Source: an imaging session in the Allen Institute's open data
# After a mouse stops working, its somatostatin cells respond less and some change their favourite picture

Twenty minutes into an hour-long visual task, this mouse drank a reward and gave up. The same eight photographs went on flashing for another forty minutes. Ten somatostatin (Sst) inhibitory neurons in its primary visual cortex were being imaged throughout, and their responses changed enough that the time of quitting can be recovered from the cells alone, to within about a minute.

On average the responses halved, but the loss was far from even. One picture lost three quarters of its power to drive the cells, while two others lost little, and at least three cells changed their favourite. A film shown at the end held a second surprise: in five minutes it drew at least as much activity from these cells as the whole hour of pictures had.

## The cells and the experiment

Sst neurons supply much of the inhibition that reaches the dendrites of cortical pyramidal cells. Other work has shown that they pool excitation from surrounding pyramidal cells and prefer large, high-contrast stimuli (Adesnik et al., 2012; Millman et al., 2020). The excitatory synapses they receive facilitate, starting weak and strengthening with repeated use, so Sst inhibition arrives with a delay (Stachniak et al., 2023, in whisker cortex). They also inhibit, and are inhibited by, a second class of interneuron, the VIP cells.

The ten cells lay 275 micrometres deep, roughly in lower layer 2/3, in a patch about 350 by 400 micrometres. They carried the calcium indicator GCaMP6f, which brightens when a cell fires. Responses below are percentages of resting brightness. An "event" is a calcium rise large enough to be detected on its own, probably a burst of spikes; weak or steady firing goes uncounted.

The mouse, a four-month-old male, saw a picture for a quarter of a second every three quarters of a second, with grey in between. The picture repeated for a run of flashes and then changed, and a lick after the change earned water. A few flashes were left out at random. The mouse had learned the task with other pictures and had met this set in three earlier sessions, so the pictures were recent acquaintances. Five minutes of grey screen came before and after the task, followed by ten showings of a 30-second film.

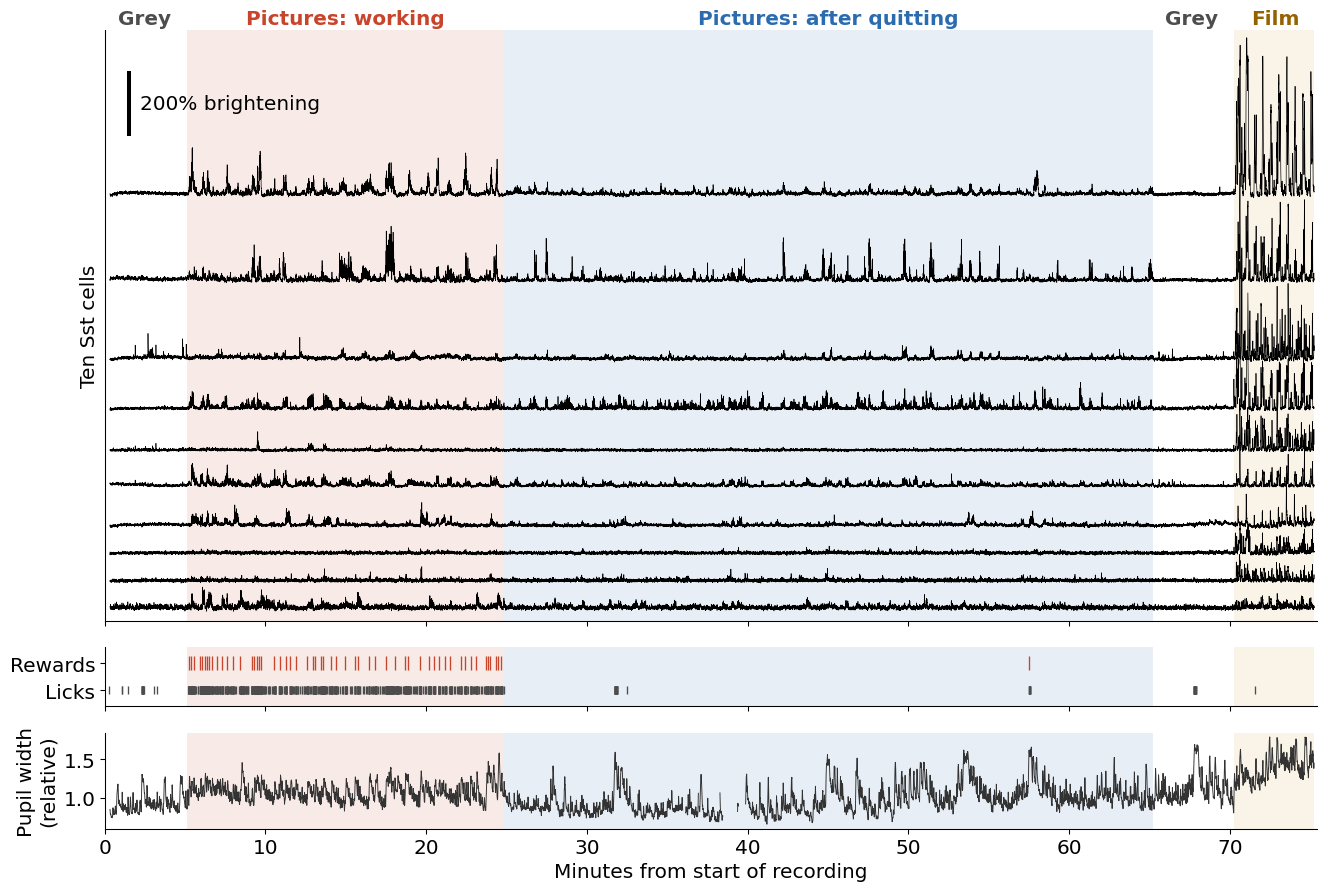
The figure shows the whole session. While working, the mouse caught 51 of 69 changes, though it also often licked too early. After quitting it caught 1 of 237. Its pupil narrowed at first and later widened again, without any lasting return to work. It sat still for most of the session.

## 1. The cells are quiet without a stimulus, and selective with one

On the grey screen the average cell produced 0.4 events a minute, and five of the ten produced none in nine and a half minutes. Pictures raised the rate to 4.4 a minute while the mouse worked. That activity was tightly locked to the flashes: 96% of events in the task began between 60 and 310 milliseconds after a picture appeared. Brightness started to rise at about 100 milliseconds and peaked near 290.

While the mouse worked, the median cell gave more than half its best response to just two of the eight pictures, its favourite included. Its sparseness was 0.43, on a scale from 0 for equal responses to 1 for responding to a single picture. Preferences overlapped: two pictures accounted for the favourites of nine cells. Even so, the ten cells' response to one flash identified the picture 58% of the time in held-out runs, against 12.5% by chance. Large responses were intermittent. The six most active cells produced an event on only 18 to 54% of flashes of their best picture.

No picture detectably suppressed any cell, although inhibition is hard to see in cells that are already quiet. Of 80 pairings of cell and picture, 61 showed excitation, or 43 once the glow of the labelled fibres around each cell was fully removed. Two cells dimmed by about 3% after rewards, but the brain shifted during licking, so that may be movement.

The likely explanation is that these cells need strong, concerted input from the local pyramidal population, which a grey screen does not provide and only some pictures do.

## 2. After quitting the response is halved, but two pictures are largely spared

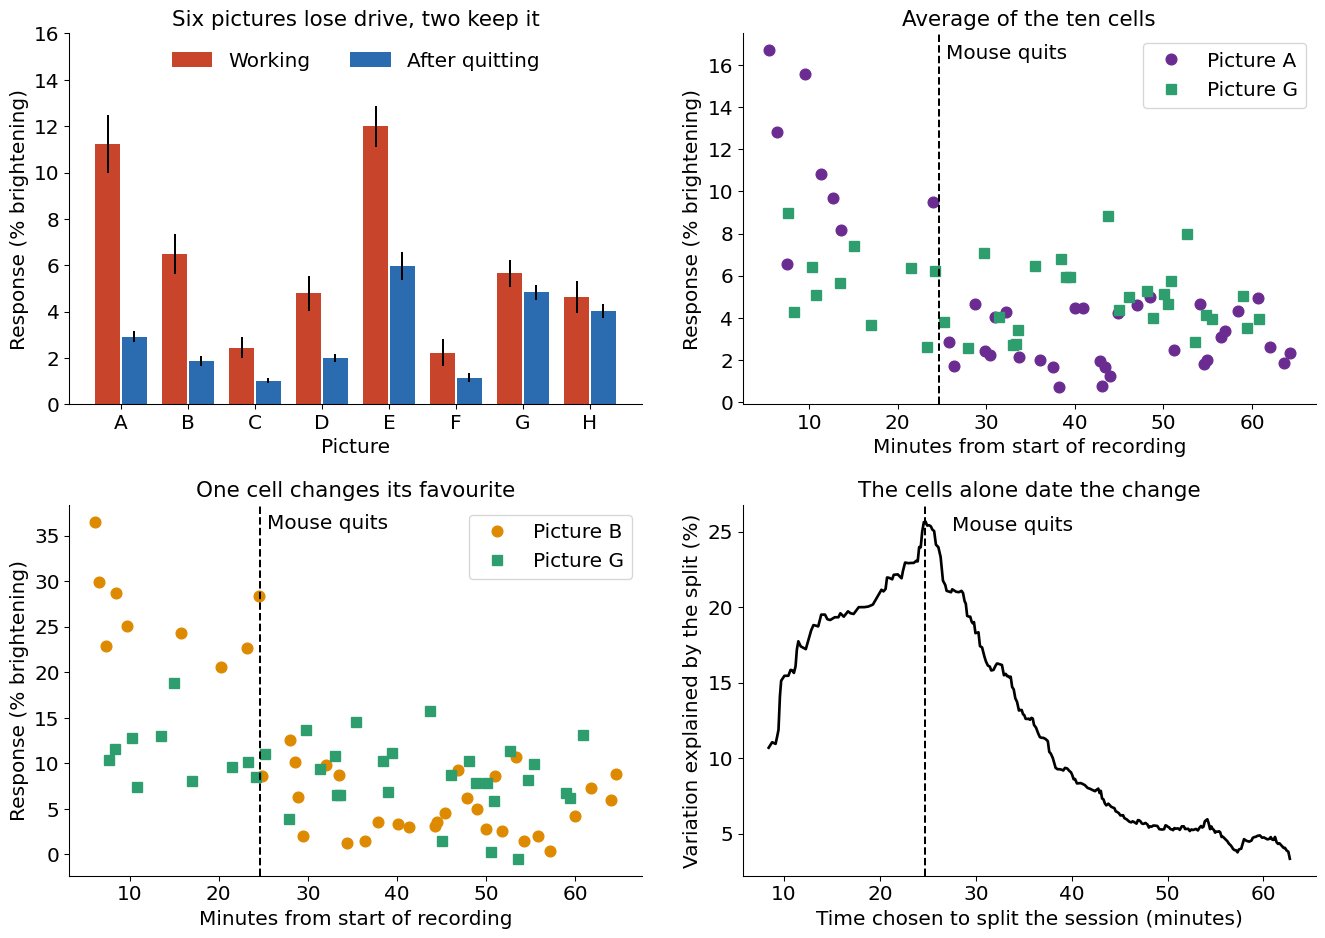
Over the first eight flashes of each run, the average response fell from 6.2% while the mouse worked to 3.0% afterwards. Individual cells kept between 24 and 88% of their response. The ten cells now identified the picture on 41% of flashes, down from 58%.

In the figure the pictures are lettered by how much they lost, and each dot is one run of flashes. Picture A kept only 26% of its response (95% interval, 20 to 34%), and every working run of A exceeded every later one. Pictures B to F kept 29 to 52%. Pictures G and H each kept about 86%, a loss too small to tell from noise. This was not simply strong responses falling furthest. B and G started at similar levels, and B lost 71% while G lost 14%.

Six or seven of the ten cells changed their favourite picture to G or H, but some were near ties, and noise alone would have changed about four. The reversal was convincing in three. The clearest example answered B with 27% and G with 11% while the mouse worked, then B with 5% and G with 8%. Its response to B was still 28% in the last working run of that picture, and was 9% in the next run, some twenty seconds later.

The population changed at the same time. Of 281 possible times at which to split the session, the one that best separates the cells' earlier and later responses falls about six seconds after the last reward of the working period, with an uncertainty of up to a minute either way.

Movement explains at most a part. With the mouse still, and with pupil size and gaze direction matched between the periods, the overall response kept 52%; A kept 32%, G 71% and H 88%. The first flash of a new picture, whose response is largely over before any reward arrives, also lost about half its effect. The focus did seem to creep through the session, and cells that dimmed lost more than cells that brightened, so the differences between cells may be partly optical. But a shift of focus would scale all of a cell's responses together, and resting brightness moved by no more than about 5% across the ten minutes around quitting.

Gradual habituation is a more serious rival. The average response fell from about 9% in the first five minutes to 5%, held there for fifteen minutes, and dropped to 3% at quitting. Most working runs of A came early, though without those first five minutes A still kept only 31%, and G and H over 80%. A step at quitting predicted held-out responses only slightly better than a smooth decay did, accounting for 45% of their variance against 43% (picture identity alone gave 30%). When each picture was allowed its own dependence on time, pupil and gaze together, the step added nothing further. The uneven loss is therefore well established here, and its timing points to a change of state on top of an early decline. It cannot be credited to task engagement as something separate from arousal and elapsed time.

A uniform change in a cell's excitability should preserve the order of its preferences. A reversal suggests that the mixture of inputs changed. One guess is that the pyramidal cells answering A and B depend on an alert cortex, or on feedback from higher areas, more than those answering G and H do.

## 3. Slow arousal favours certain pictures, and brief arousal lifts them broadly

The forty minutes after quitting offer a separate test of that idea, because the pupil, a common index of arousal, kept wandering while the mouse sat still. In the fifth of flashes with the widest pupil, picture A drew 1.9 times the response it drew in the fifth with the narrowest. For H the ratio was 1.2, and for G it was 0.7, or 1.0 allowing for shifts of gaze. The match with quitting was loose: E gained most, at 2.6, and B only 1.4. Across all 80 pairings of cell and picture, the responses that grew most with pupil size in the idle mouse tended to be those that had been most enhanced during work (correlation 0.43; p < 0.001 against shuffled pictures). A wide pupil thus went with a partial return of the working pattern, though picture A never regained its full size.

Brief arousals acted differently. Flashes drew 1.6 times more response when the pupil was widening fastest, during and just after the flash, than when it was narrowing fastest. Widening before the flash predicted almost nothing, perhaps because the pupil lags the cortex. The direction was the same in all ten cells and for all eight pictures, including G. It also held when the brain was steadiest. The link was modest from one flash to the next, with a correlation of 0.21.

Short bouts of walking likewise raised picture responses about 1.5-fold, both before and after quitting. Walking in front of the grey screen did not recruit the cells, although there were only 33 seconds of it. This agrees with the finding that locomotion boosts Sst cells during visual stimulation but hardly drives them in darkness (Pakan et al., 2016).

The simplest account of VIP cells, in which arousal makes them silence Sst cells, predicts the opposite sign. Here any such inhibition seems to be outweighed, probably by stronger pyramidal drive. That slow and brief arousal use different routes into the circuit is a guess.

## 4. The second flash of a new picture beats the first

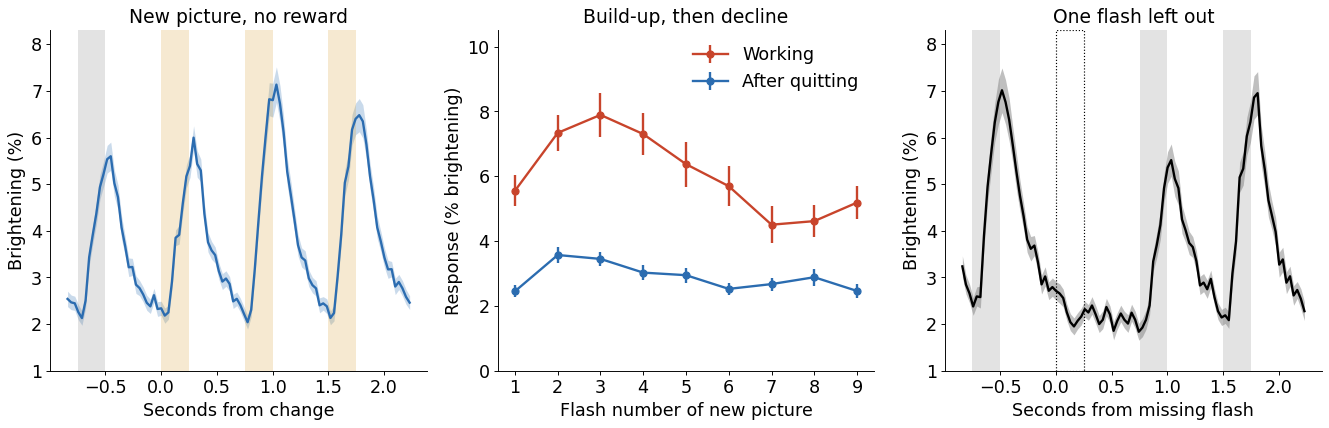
A detector of change should respond most when a new picture first appears. These cells responded more when it came again. The cleanest evidence comes from 228 changes after quitting, when no reward followed. The first flash of the new picture drew about the same response as the last flash of the old one (ratio 1.04). The second flash drew 46% more than the first (95% interval, 29 to 67%). The response then sank back to its starting level by about the sixth flash, some four seconds after the change.

The increase was still 39% on changes where the pupil did not widen, so a startle does not explain it. It was individually reliable in five cells, two of which roughly doubled their response. Two other cells showed no increase. Opposite kinds of adaptation among Sst cells have been reported before, with a minority strengthening during prolonged stimulation (Heintz et al., 2022).

In the working mouse the second flash gained 32% and the peak came on the third, though reward and arousal probably contribute there. Two observations suggest that change itself is not ignored. During work the first flash drew about 1.4 times the response to the preceding one, a borderline difference. And the mesh of labelled fibres around the cell bodies responded 1.5 times more to a change even after quitting. Those fibres may belong partly to other Sst cells that behave differently.

The rise and fall could come from two opposed processes: a quick build-up of excitation in the Sst cell, and a slower adaptation of the pyramidal cells that feed it.

## 5. The build-up fades in a gap and carries over between pictures

The cells did not respond to a missing flash. Only 3 of 175 omissions were accompanied by an event in any cell, compared with 23% of real flashes. The gap did leave a trace, shown at the right of the figure above. The next flash drew 22% less than its neighbours (95% interval, 10 to 34%), and the one after was back to normal. A circuit limited by fatigue would have responded more after a rest. Here, lengthening the grey interval from 0.5 to 1.25 seconds made it respond less.

The build-up also did not require the same picture twice. When one of a cell's effective pictures replaced another picture that had also driven it, the first response was 50% larger than when it replaced an ineffective one (p < 0.005, for the same cell, picture and period). By the second flash that advantage had shrunk to an unreliable 9%. What seems to matter is whether the cell, or the circuit around it, was driven within the last second.

Facilitating synapses are the natural candidate, provided that the two pictures recruit some of the same inputs. But facilitation is usually studied at intervals of tens of milliseconds, far shorter than these gaps. VIP cells could contribute to the dip after an omission, since they ramp up during omissions of familiar pictures, though much less with novel ones (Garrett et al., 2020). The indicator could contribute too, because it brightens disproportionately when calcium is left over from earlier firing. Electrical recording would be needed to establish how much of the build-up is extra spikes.

## 6. A film drives the cells far harder than the task does

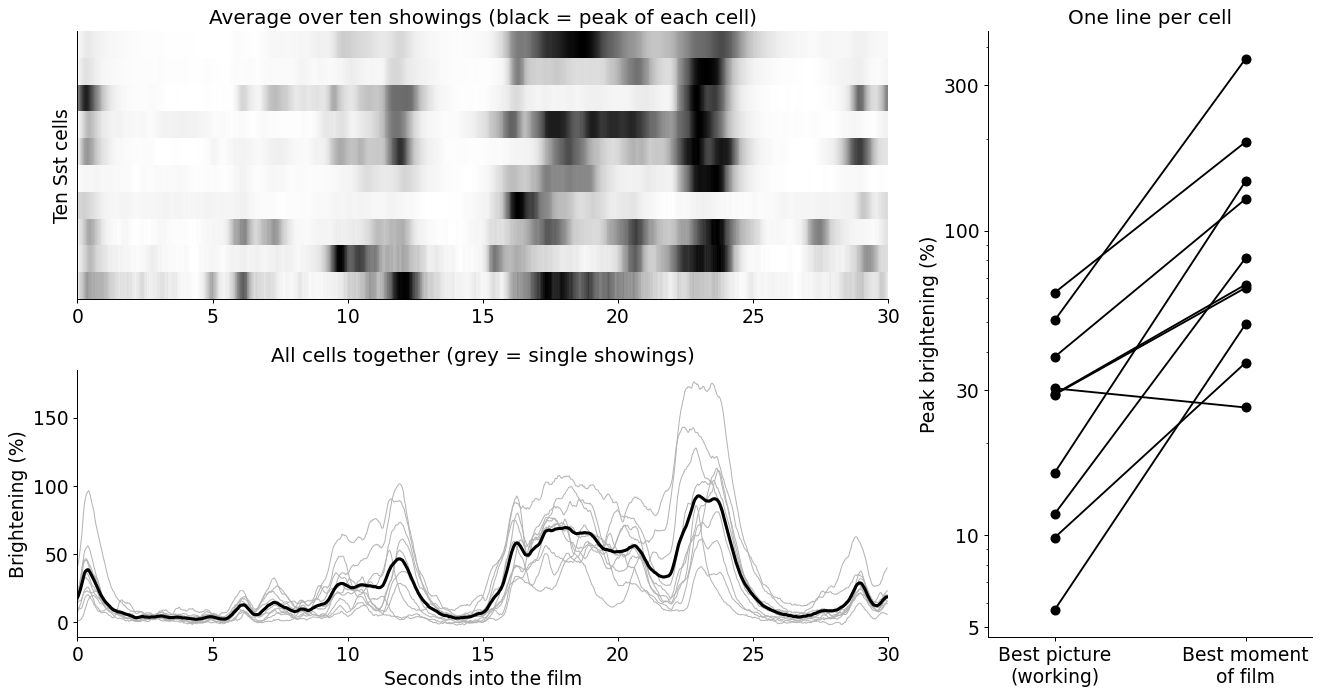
The cells produced 2,360 events in five minutes of film and 1,757 in sixty minutes of pictures. One long surge counts as many events, and the total brightening in the two periods was about equal. The film rate, 47 events per cell per minute, was about eleven times the rate during work, and the typical film event was twice the size of a picture event. The best moment of the film drew a median 3.5 times the peak response to the best picture, with a range from 0.9 to 9.1. Nine cells more than doubled their peak.

Two cells barely responded in the task. They produced 9 and 12 events in the whole hour, and their average picture responses were hardly larger than the glow of the surrounding fibres. In the film they produced 109 and 225 events. This also shows that the weak responses after quitting did not come from failing cells.

The pupil was wide during the film, but with the mouse still and pupil size in the same range, the film gave 44 events a minute against 6 during work. Activity followed the film's content: in every cell, the averages of odd and even showings matched, with correlations from 0.71 to 0.98. The first two showings drew about twice the response of later ones.

Sustained input is the probable cause. A quarter-second flash may end just as a facilitating pathway gets going, whereas a film can keep it active for seconds. Motion, contrast and the indicator's exaggeration of sustained firing may all add to the difference.

## 7. During the film, the cells rise and fall together

The film's drive was concentrated in time. A nine-second stretch, 30% of the film, held 65% of the signal, and for seconds at a time elsewhere all ten cells were nearly quiet. Eight cells reached at least three quarters of their own peak in the same brief passage, about 23 seconds in. The average time courses of two cells correlated at 0.53, against zero when shifted in time. Removing the whole signal of the surrounding fibres lowered this only to 0.48. Departures from the average on single showings were shared too, with a correlation of 0.46, compared with 0.14 for single picture flashes.

Ten cells cannot settle whether distance matters. Cells less than 150 micrometres apart had more similar film responses than cells more than 250 micrometres apart, 0.58 against 0.39. But that trend rested on one outlying cell and was unreliable without it. Similarity of picture preference showed no relation to distance over the 65 to 377 micrometres sampled.

The shared activity is what would be expected if neighbouring Sst cells draw on widely overlapping pools of pyramidal cells. During the film, dendrites in this patch probably receive Sst inhibition in shared waves lasting seconds, with quiet stretches between them.

## What this session suggests

These are ten cells in one mouse that quit once, and Sst cells too quiet to be detected are missing from the sample. No pyramidal or VIP cells were recorded, so every mechanism above is an inference. The pictures and film were not available for inspection, which leaves open what set G and H apart.

Within those limits, the cells behaved as though they track how strong and how sustained local visual excitation is. They were quiet on grey, modestly active for one flash, more active for a second, and most active for a film. Their picture preferences were less fixed than a tuning curve implies. Measured twenty minutes apart, in a working and then an idle animal, the same cell could rank the same two photographs in opposite order.

